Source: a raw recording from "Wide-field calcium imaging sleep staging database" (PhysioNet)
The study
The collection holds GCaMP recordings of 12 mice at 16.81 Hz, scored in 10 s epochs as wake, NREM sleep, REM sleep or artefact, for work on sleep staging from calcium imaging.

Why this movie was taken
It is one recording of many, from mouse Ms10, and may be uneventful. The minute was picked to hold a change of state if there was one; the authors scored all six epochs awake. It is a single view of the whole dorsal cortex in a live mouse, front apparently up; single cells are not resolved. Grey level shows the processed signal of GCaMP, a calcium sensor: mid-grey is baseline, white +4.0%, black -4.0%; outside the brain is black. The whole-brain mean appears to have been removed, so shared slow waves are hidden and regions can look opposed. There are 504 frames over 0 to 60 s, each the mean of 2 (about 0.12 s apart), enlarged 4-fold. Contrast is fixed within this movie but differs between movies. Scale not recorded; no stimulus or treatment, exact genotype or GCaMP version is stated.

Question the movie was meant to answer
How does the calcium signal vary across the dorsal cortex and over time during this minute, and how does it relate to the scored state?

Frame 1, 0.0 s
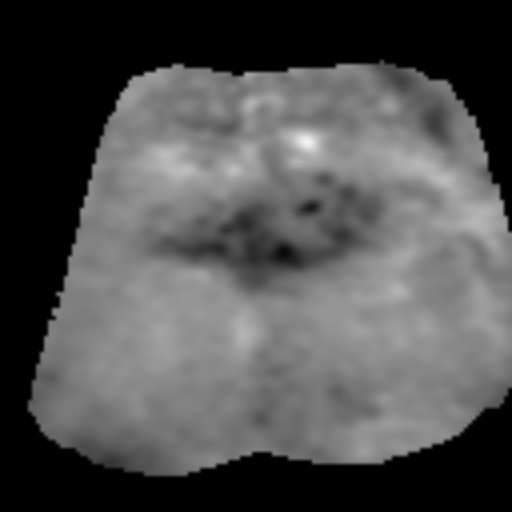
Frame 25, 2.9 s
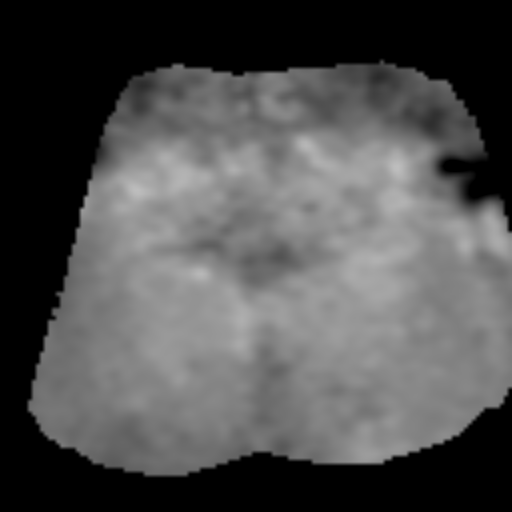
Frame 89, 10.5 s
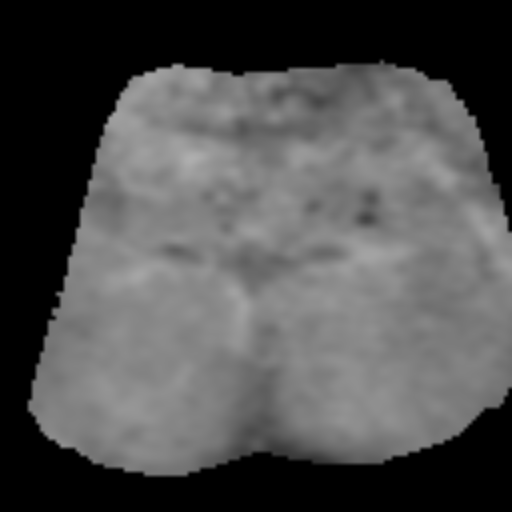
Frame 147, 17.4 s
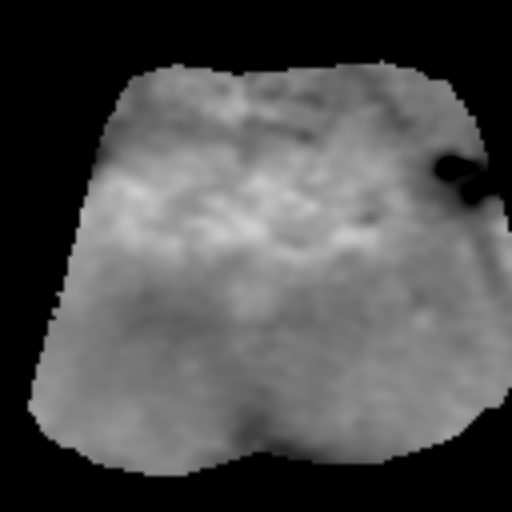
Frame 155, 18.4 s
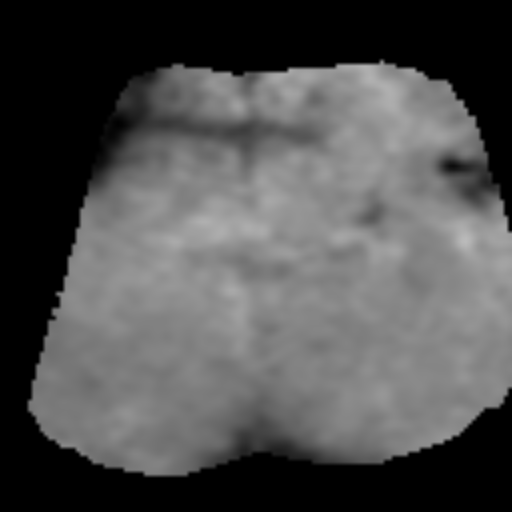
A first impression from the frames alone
Fine spots in the medial band reverse sign in place over the minute. Seen: a small spot beside the midline is among the darkest points at 0.0-1.7 s and among the brightest from about 39 s onward, in the same position; its neighbours and the sharp band outline behave similarly. Inference: one fixed spatial template seems to be multiplied by a slowly changing amplitude that crosses zero, which is unusual for spontaneous cortical activity. Candidates are vessels with imperfect haemodynamic correction, baseline or filter drift, photobleaching differences, slow axial movement, or a truly slow arousal signal with vessel-related texture. Lateral displacement alone should usually give paired bright and dark edges rather than spots of one sign.

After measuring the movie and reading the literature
Fixed bright-or-dark spots are repeatable local gain differences
Small spots in the front-middle of one mouse's cortex go from dark to bright in place, mostly because they are fixed sites where the processed calcium signal swings more than in their surroundings, a pattern that reappears in both other recordings of this mouse that were opened; why those sites swing more is not known.

What could not be tested comes first: these movies contain no raw baseline, no reflectance and no data before mean removal, so the cause of the spots stays open. What can be settled is that they are real and fixed.

Fine texture in the first 1.7 s and last 15 s is anticorrelated at -0.81, exactly at zero shift and far outside shifted controls. The named spot climbs from -1.9% to +2.2% while its surround goes from -0.4% to +0.7%. Of spots chosen from the other two recordings of this mouse, 14 of 17 and 12 of 17 flip, against about 6 of 17 by chance.

The same pattern exists without the slow change. A map of how strongly each site follows its region is nearly the same in 3 of 3 recordings of Ms10 (r 0.84-0.95), survives references taken from the other hemisphere or the back of the brain, and is present in NREM. Scored with a map from another recording, rapid events carry it with the expected sign in 20 of 21, 13 of 14 and 15 of 15 cases. The spots are thus fixed sites of high gain, darkest when the band is below baseline and brightest when above it. Crossing zero needs no special mechanism, because zero is set by processing (inference).

The first reader's one template with one slow amplitude is only partly right. The coarse band jumps near 2.5 s, but fine contrast crosses zero near 16 s. Gain maps explain 53% of the fine change, and slow drift fits them poorly (r 0.15-0.38). A slow additive texture, perhaps movement, vascular residue or detrending, must be added. The other two Ms10 movies do not show the slow reversal.

Processing could have helped to produce it. Subtracting a brain mean from pixels of unequal gain leaves signed copies of the shared signal. Detrending sets the baseline, and a one-minute excerpt can make a passing change look like a trend. Averaging two frames cannot create fixed spots; smoothing sets their apparent size (inference).

Nor is reversal special to this mouse: fine texture reverses between some 5 s blocks in 3 of 3 other mice, down to r -0.76, with vessel-like patterns in two. That favours an optical or vascular reading, though incoherent noise only 5-7% higher at high-gain sites argues against simply dim baseline. Real neural patches remain possible but unlikely.

All six epochs were scored awake, so this is no scored sleep transition. The nearest paper opened, PMC12119086, documents spatially uneven vascular effects on fluorescence. Only this instance is new.

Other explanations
1. Global signal times gain, then mean removal: subtracting the brain mean from pixels of unequal gain leaves (gain-1) times the global signal, which gives signed spots and an opposed back of the brain. About 40%; compatible with, and a version of, the main explanation. Band and posterior fast signals are opposed (r -0.59, -0.35, -0.49). Not testable without unsubtracted data. 
2. Incomplete haemodynamic correction at vessels, as the reason for unequal gain: about 30%. For: Ms7 and Ms8 show vessel-like fine texture (by eye) with block reversals, and haemodynamic occlusion is spatially heterogeneous. Against: the pattern persists at 2-4 Hz, though heartbeat aliasing cannot be excluded. 
3. Axial movement or focus: as source of the slow additive part about 35%; as sole cause of the spots about 12%. For: slow drift fits gain poorly; edge artefacts at large events (stills). Against: the same map in NREM and three frequency bands; zero lateral shift; gradient of the noise map explains under 2%. 
4. Photobleaching, filter or detrending drift as sole cause: under 5%. Rapid events carry the pattern; Ms10_fc4 has no trend (linear fit 0.05, against 0.92 in fc3 and 0.62 in fc7). It may set where zero lies. 
5. Low baseline brightness at the spots: weak support. Incoherent noise is 5-7% higher at highest- than lowest-gain pixels, fine r with gain 0.19-0.28, against named-spot gain 1.55-1.72 versus 0.93-1.19 in its ring. Noise is only a proxy. 
6. Chance texture: excluded. 
7. Neural patches: see novel case. Percentages overlap because several can act together.

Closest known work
Nearest: PMC12119086 (opened, passages). Same: activity-independent GFP brightness changes by about 1% with behaviour, varies across cortex and follows vessel diameter. Differs: mainly two-photon GFP, no fixed sign-reversing spots in passages read. Left as new: only this instance, a gain map repeated across 3 recordings of one mouse. 
PMC5648115 (opened, passages): same kind of transcranial Thy1-GCaMP6f imaging and processing; large-scale connectivity, no fine gain texture in passages read. 
PMC7647397 (opened, passages): models local optical effects of surface vessels and blur of wide-field fluorescence; no time-varying template. 
PMC4177405 (opened, passages): Thy1-GCaMP6 lines differ in labelled layers and density; no mesoscale patch map in passages read. 
PMC7318612 (abstract only): z-motion artefacts in two-photon imaging.

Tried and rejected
Lateral displacement: best match at zero shift. Start-up transient shared by all-awake recordings: absent in Ms10_fc4. Repeated frames and clipping. Circular gain reference: pattern survives references that exclude the tested pixels. First noise proxy: r 0.64 with the spots but included coherent signal; after removing 10-80 components 0.10-0.20. Single template with single amplitude: fails on timing and leaves 47% of fine variance. 'No reversal in other mice', stated in my first draft: withdrawn, since matched boxes show block reversals in 3 of 3 other mice. Not testable: raw baseline, reflectance, vessel map, full recording, data before mean removal.

